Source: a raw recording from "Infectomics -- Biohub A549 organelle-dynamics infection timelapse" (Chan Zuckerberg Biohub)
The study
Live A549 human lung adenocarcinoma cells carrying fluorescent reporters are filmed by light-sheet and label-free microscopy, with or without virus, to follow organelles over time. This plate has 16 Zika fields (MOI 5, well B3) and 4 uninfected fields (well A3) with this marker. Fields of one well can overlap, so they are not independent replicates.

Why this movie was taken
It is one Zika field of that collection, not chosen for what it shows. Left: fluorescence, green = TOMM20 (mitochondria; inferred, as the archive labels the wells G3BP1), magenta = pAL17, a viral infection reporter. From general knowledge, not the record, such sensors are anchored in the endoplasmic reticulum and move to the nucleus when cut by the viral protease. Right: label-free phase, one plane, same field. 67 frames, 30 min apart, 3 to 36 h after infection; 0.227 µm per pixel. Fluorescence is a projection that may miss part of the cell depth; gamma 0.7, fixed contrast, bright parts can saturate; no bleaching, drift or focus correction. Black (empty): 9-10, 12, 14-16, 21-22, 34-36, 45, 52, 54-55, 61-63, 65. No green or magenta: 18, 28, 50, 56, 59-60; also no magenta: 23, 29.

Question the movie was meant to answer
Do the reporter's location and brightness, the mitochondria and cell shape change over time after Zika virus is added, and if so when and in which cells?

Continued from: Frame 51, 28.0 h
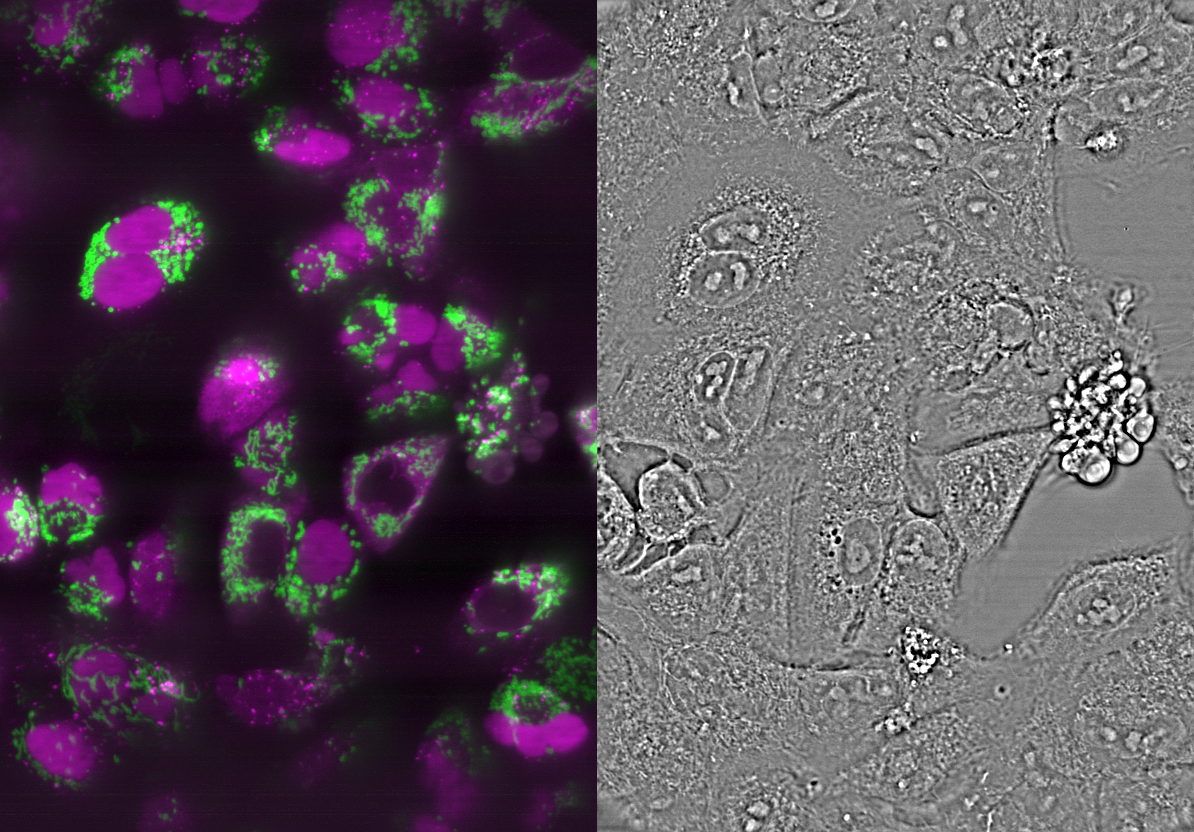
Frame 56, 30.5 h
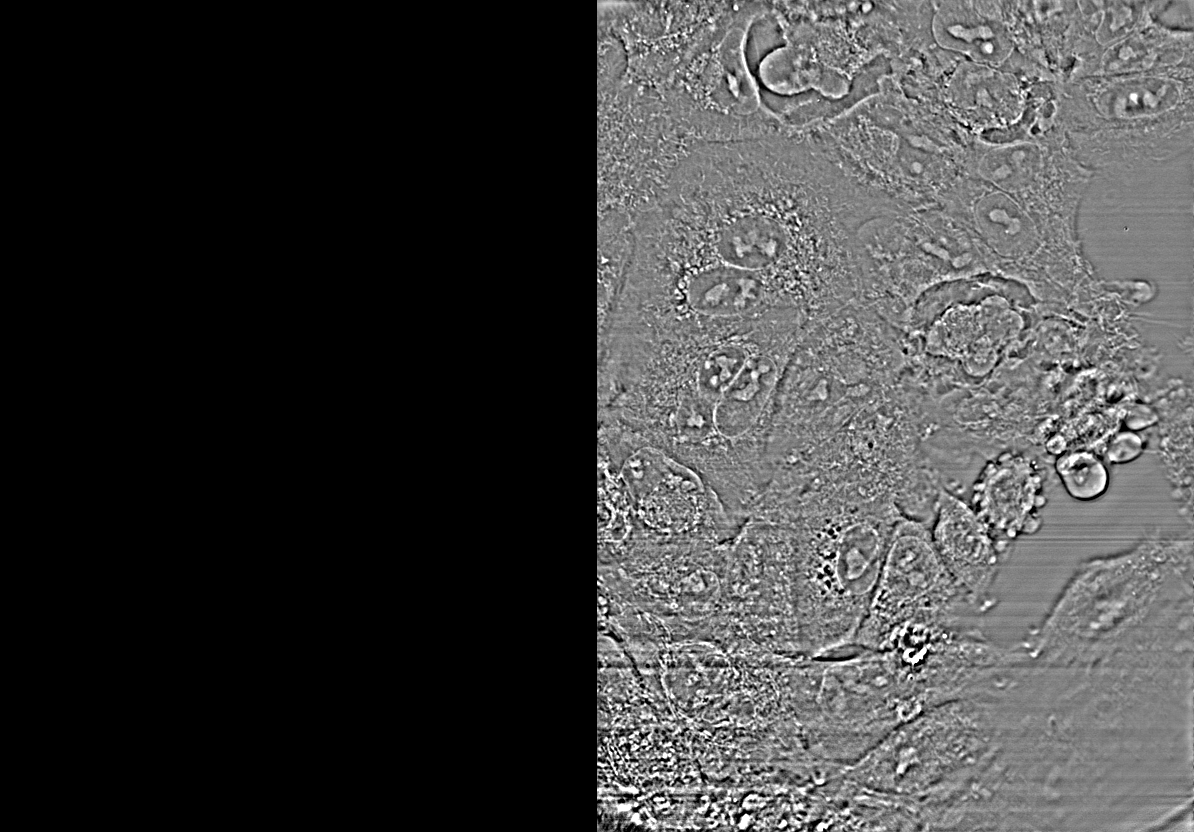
A cell that had escaped nuclear reporter for most of the movie now gains it. In the brightest cell's compact daughter, nuclear pAL17 rises about threefold between 26.5 and 29 h, from half the level of the surrounding cytoplasm to at least equal to it, although the rim is still visible. Viral protease probably became active in this cell late.

Clear chambers now surround three cells with lobed, pAL17-filled nuclei indented by a rounded mitochondrial mass: the left-edge cell, the central cell and one near the top, all by 29 h. By 30.5 h the upper chamber is larger and the central one persists, while the left-edge chambers have closed or collapsed. Uninfected fields show no such chambers, so they probably mark advanced infection, whether as swollen ER or as gaps left by retraction.

The dark-nucleus cell at the sheet edge instead enters mitosis. It is a sphere on retraction fibres at 29 h, with mitochondria ringing a pAL17-poor centre that is probably chromosomes. At 30.5 h two cells occupy its place, probably daughters, one heavily blebbed.

The dying cell shows few distinct mitochondria at 29 h, perhaps through focus, and later balloons into fewer, larger blebs. The binucleate cell stays spread, its mitochondria clearly hollow at 29 h. Reporter changes after 29 h are unknown.

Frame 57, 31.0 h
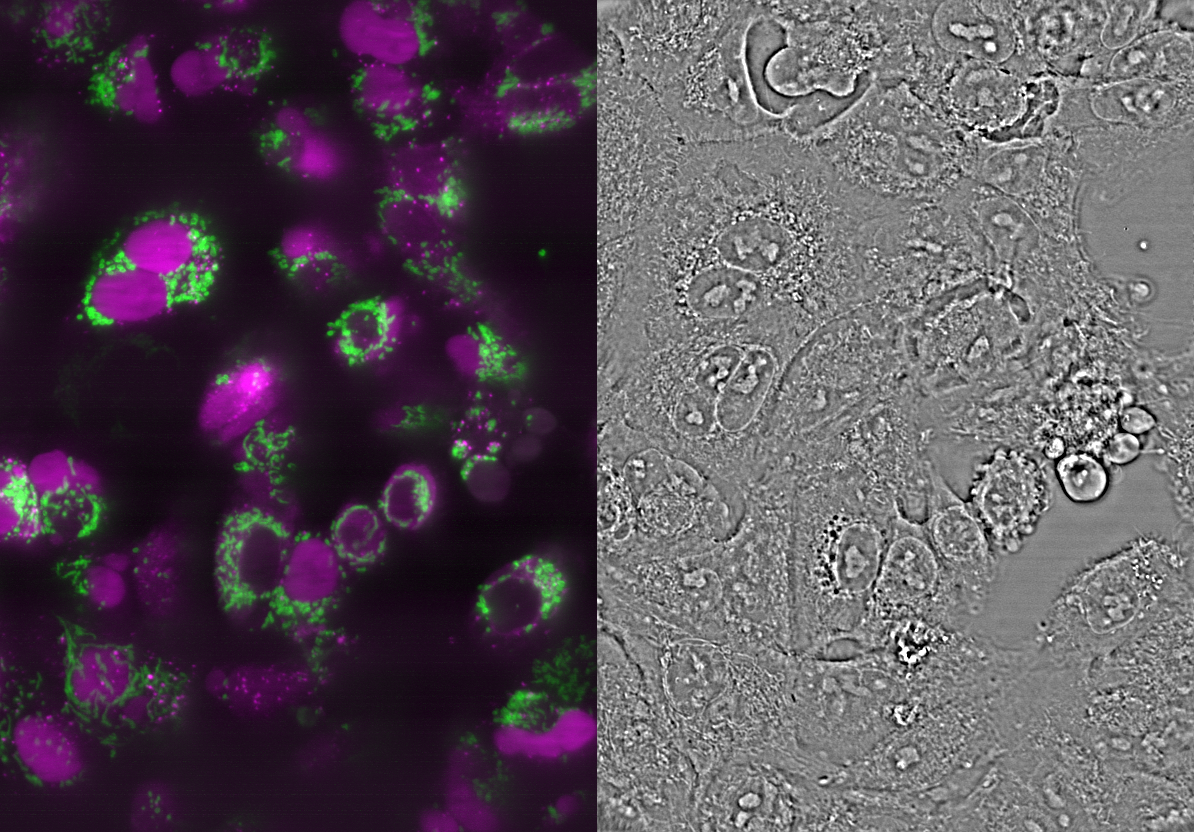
The sheet-edge cell's division is now supported by fluorescence. The two small cells in its place each have a ring of mitochondria around a nucleus that holds less pAL17 than the surrounding cytoplasm. At about 2 h after their parent's rounding, pAL17-filled cells had re-imported their reporter, so these daughters probably inherited little cleaved reporter, although import may be incomplete. One is still heavily blebbed.

The brightest cell's compact daughter keeps diffuse pAL17 across its nucleus, beside an intense reporter spot, so its late nuclear gain at 29 h was not a single-view flicker.

The central cell's chamber has largely collapsed within 30 min, while the upper one stays open and holds neither marker, beside a pAL17-filled nucleus and a rounded mitochondrial mass. Such fast closure favours a fluid space, but swollen ER is not excluded. In the central cell a mitochondrial ring encloses a pAL17-poor area with reporter to one side, perhaps a replication compartment pressing the nucleus.

The dying cell shows clustered mitochondrial dots, and its blebs retain faint pAL17, so complete lysis is unlikely. The binucleate cell keeps filled nuclei and hollow mitochondria.

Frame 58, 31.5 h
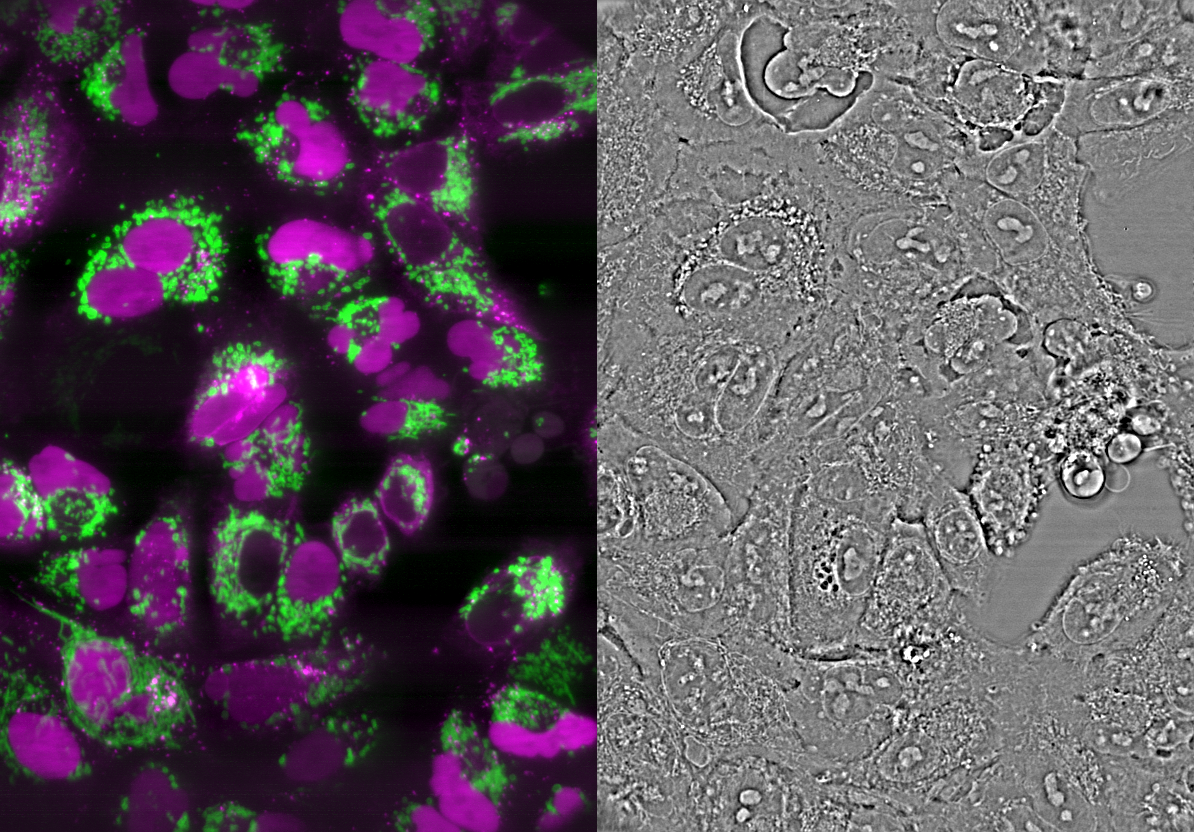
The nuclear deformation I suspected is now easier to see. In the central cell, several rounded pAL17-filled nuclear lobes surround a reporter-poor area bordered by mitochondria, so the reporter I placed to one side at 31 h was probably only part of this nucleus. Just above it, another filled nucleus is indented by a mitochondrial mass. Zika builds compartments beside the nucleus in other cells [PMC13517270], but the central cell is probably a daughter of the divisions near 19 h, so abnormal nuclear reassembly is at least as likely.

Sharper focus probably explains the general gain in TOMM20 and most newly visible filled nuclei. One gain is real: the brightest cell's compact daughter now holds evenly spread pAL17 inside a bright nuclear rim, more than three times its nuclear level at the equally sharp 26.5 h view, so cleavage has begun there late. The two adjoining dark-nucleus cells near the sheet edge stay dark even now, supporting a real difference from their filled neighbours.

The recent sheet-edge daughters also keep reporter-poor nuclei about 2.5 h after their parent was seen round, making slow import less likely. The blebbed one flattens and smooths, probably respreading. The dying cell has fewer visible mitochondrial dots, yet its blebs still hold faint pAL17; the upper chamber is unchanged.

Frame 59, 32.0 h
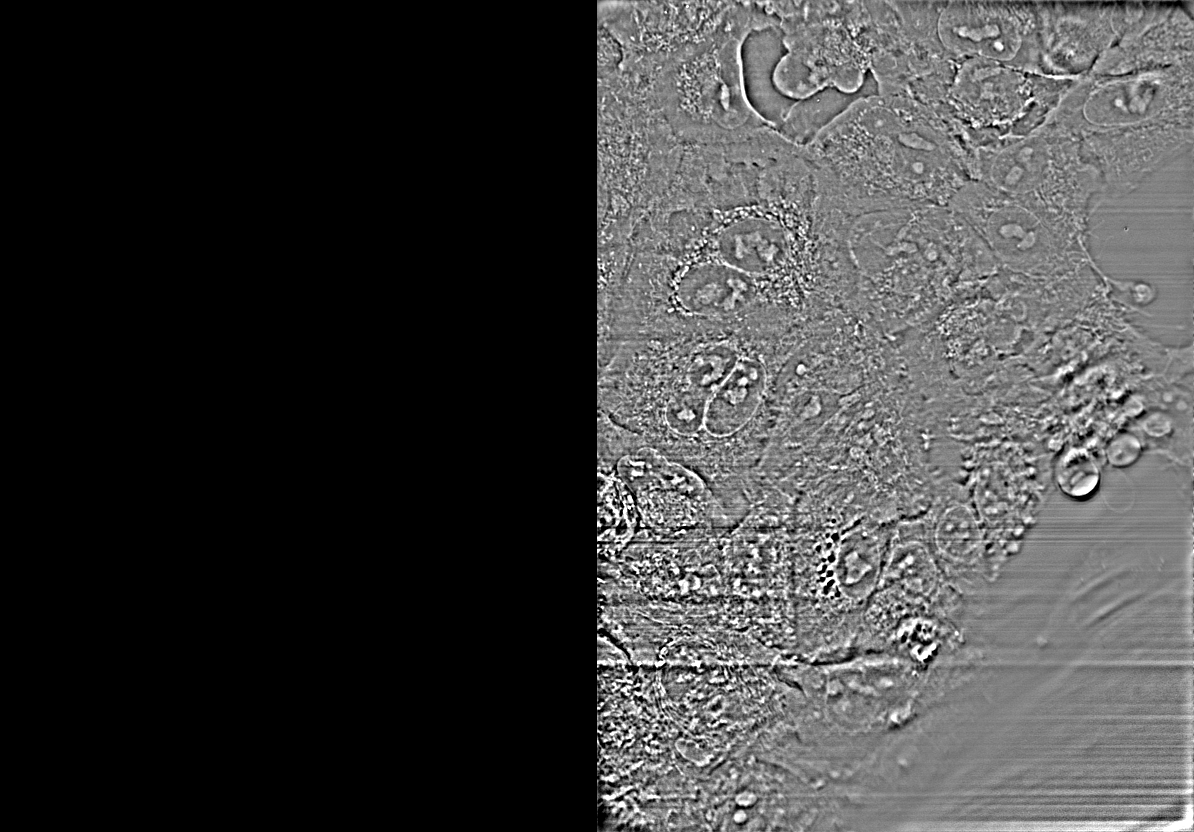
The fluid spaces around the deformed cells behave differently from one another over this half hour. The central cell's remaining crescent-shaped gap is no longer visible, and the cell's rim now merges with the surrounding sheet. The upper chamber stays open around its scalloped cell body. Membrane closing over a fluid gap would explain the rapid loss better than resorption of a fixed ER vacuole, although poorer focus may hide some of the edge.

The dying cell keeps several smooth blebs beside a lumpy mass, so its remnant has not dispersed. The sheet-edge daughter I called smoother at 31.5 h has a coarse, knobbly margin again, which suggests unsettled cortical blebbing rather than steady respreading. Both binucleate cells stay flat with clear nucleoli. Small dark droplets are now numerous beside the nucleus of the left partner of the formerly blebbed pair; uninfected cells build up similar droplets, so this is probably lipid storage unrelated to virus.

The spread cells at the lower free edge seem to vanish, but banding and lost focus there prevent calling this detachment. Fluorescence was not recorded, so pAL17 location and mitochondrial state are unknown.

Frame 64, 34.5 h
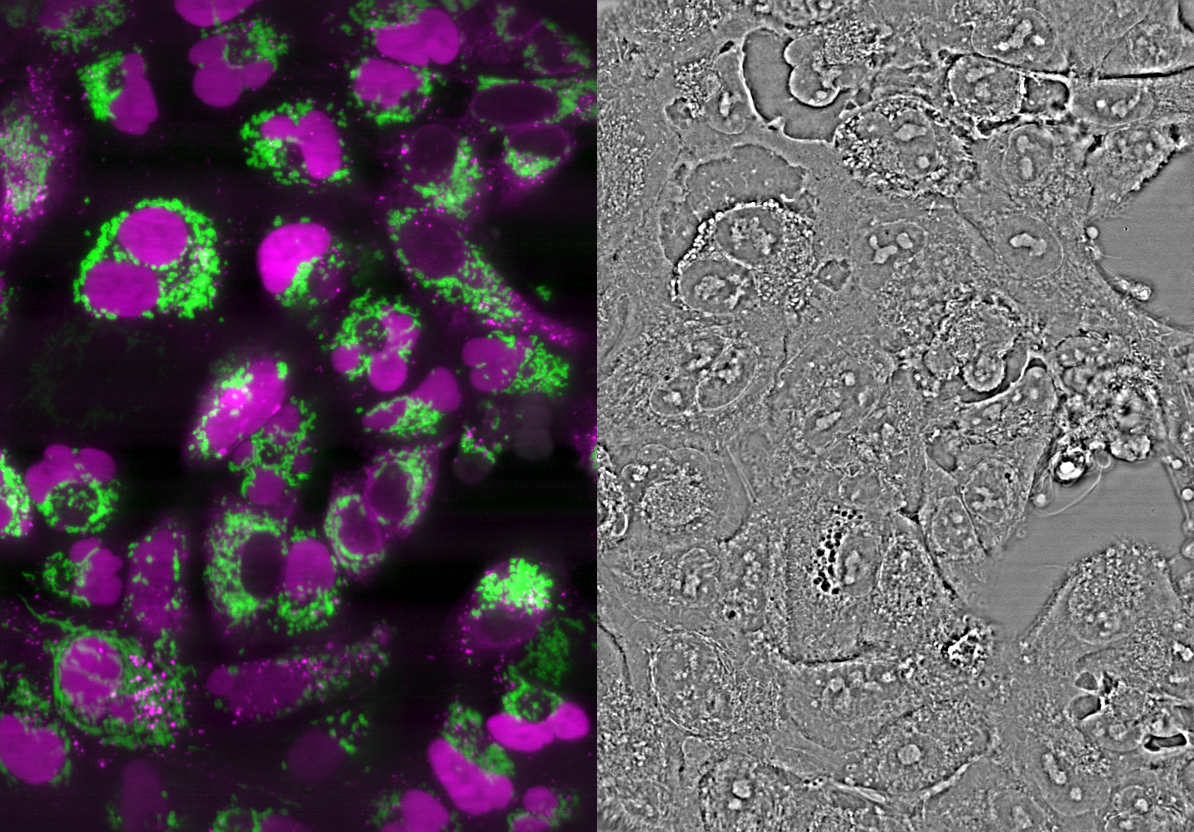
The recent sheet-edge daughters finish respreading without filling their nuclei. The formerly blebbed one is still knobbly at 32.5 h but flat and smooth by 34.5 h. Both keep rimmed nuclei and rod-like mitochondria about 5.5 h after their parent was seen round; the upper nucleus is clearly reporter-poor and the lower one approaches only the level of its cytoplasm. Slow import is now very unlikely, which fits little cleaved pAL17.

The brightest cell's compact daughter has completed the opposite change: its nucleus is evenly filled at about twice the surrounding cytoplasm, its rim no longer stands out, and nuclear signal is almost five times that at 26.5 h. Release of reporter can therefore start a day after virus addition.

Other filled nuclei are lobed or bent around mitochondria-bordered, reporter-poor areas, possibly viral replication compartments. New clear gaps appear beside the left binucleate cell, near the dying cell and among lower-edge cells with crescent nuclei; the upper chamber persists. Retraction or ER swelling could produce them.

The lower-edge cells have not detached: one is already visible at 32.5 h, so focus and banding hid them. The droplet-bearing left partner still pairs a dark nucleus with threadlike mitochondria beside its filled neighbour, the original droplet cell. The second surviving binucleate cell carries almost no reporter, so its infection cannot be judged.

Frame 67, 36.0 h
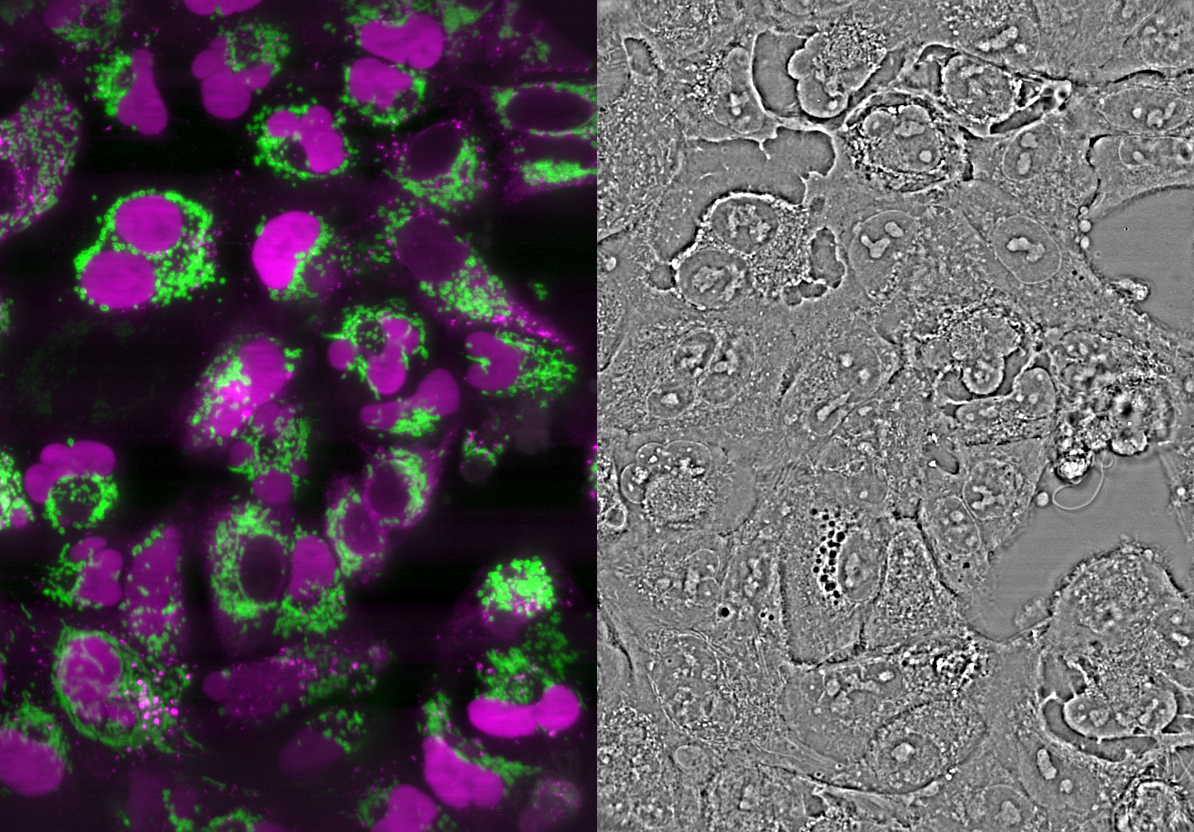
The cells with pAL17-filled nuclei keep pulling away from the sheet. Beside the left binucleate cell, the crescent gap widens and by 36 h looks as smooth as the cell-free areas, while a second gap opens on its other flank. Another gap now wraps the lower-edge cell with the crescent nucleus. This favours retraction from bare substrate over swollen ER, at least here; weakened adhesion late in infection could cause it.

In the lower right corner, a filled, lobed nucleus loses its sharp pAL17 pool by 35.5 h as its cell rounds up roughly. Envelope breakdown at mitosis or early death would both release the reporter, and the movie ends before deciding.

The left binucleate nuclei now hold about eight times the pAL17 of their cytoplasm, yet they remain oval; lobed nuclei elsewhere stay bent around mitochondria-bordered areas, and one notch admits mitochondria. The dark nucleus of the droplet-bearing left partner stays at less than half its cytoplasm, so the split between cells persists to the end. Mitochondria remain perinuclear, without general collapse. Uninfected cells at this age have dim, oval, reporter-poor nuclei and no such gaps, so infection probably explains the filling and the gaps, and at least helps deform the nuclei.

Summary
Zika makes its proteins at the endoplasmic reticulum, and pAL17 probably reports the viral protease there by releasing a fragment that enters the nucleus, as related sensors do [PMC9640912]. Until about 11 h nuclei held no more reporter than their cytoplasm. Some cells exceeded it by 14.5 h and most by 17.5 h. In the left binucleate cell the nuclear-to-cytoplasmic ratio was about 1 until 12.5 h, 2.4-3.1 at 19 h and 8 at 36 h; nuclear signal rose while the cytoplasm fell and TOMM20 did not change in step. The brightest cell's compact daughter stayed dark until 26.5 h, then filled by 34.5 h. Division continued throughout. Filled cells divided near 19 h and their daughters refilled within about 2 h, whereas the dark sheet-edge cell dividing near 29 h gave daughters without a filled pool. Indented or lobed nuclei appeared from about 16 h and were widespread from 21 h, chiefly after division. Clear gaps formed around filled cells from 26 h. One binucleate cell collapsed by 25.5 h, probably dying. Mitochondria stayed perinuclear, without general collapse.

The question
Yes for the reporter and partly for shape. pAL17 moves from perinuclear to nuclear mainly between 12.5 and 19 h, cell by cell, with a late convert at 27-34.5 h. The dark left partner beside the original droplet cell and the sheet-edge daughters remain exceptions. In three uninfected fields reporter dims overall and nuclei stay oval and near or below their cytoplasm, with no such gaps, so general expression or a basal pool does not explain the change; another Zika field also mixes filled and dark cells. Blebbing, droplets and division occur without virus and are not signs of infection. Mitochondria rearrange around deformed nuclei and look hollow or granular in some filled cells, but no mitochondrial change tracks reporter location reliably. Missing frames and focal shifts blur onset times, infection is not marked independently, and there is one well per condition.

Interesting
First, nuclei become lobed mostly in cells that divided, while the filled but undivided left binucleate nuclei stay oval. Reassembly after mitosis in infected cells may go wrong, or replication compartments may press on newly formed nuclei. The deformation is clear, its cause only moderately likely. Staining dsRNA, NS3, reticulum and lamin in tracked divided and undivided cells would separate these.

Second, clear gaps open, and some close within half an hour, mostly around filled, deformed cells. Near the left binucleate cell they resemble bare substrate, and membrane partitions cross the left-edge chambers, so I favour retraction, with moderate confidence; swollen reticulum remains possible elsewhere. A membrane dye, an extracellular fluid tracer and a lumenal reticulum marker would decide.

Third, one cell held its nucleus dark for about 15 h after division, beside filled neighbours, and then filled it. It may have been infected late by virus from its neighbours, or may have held an early infection in check. The change is certain, the reason unknown. Viral RNA imaging, or blocking spread after the first round, would distinguish them.

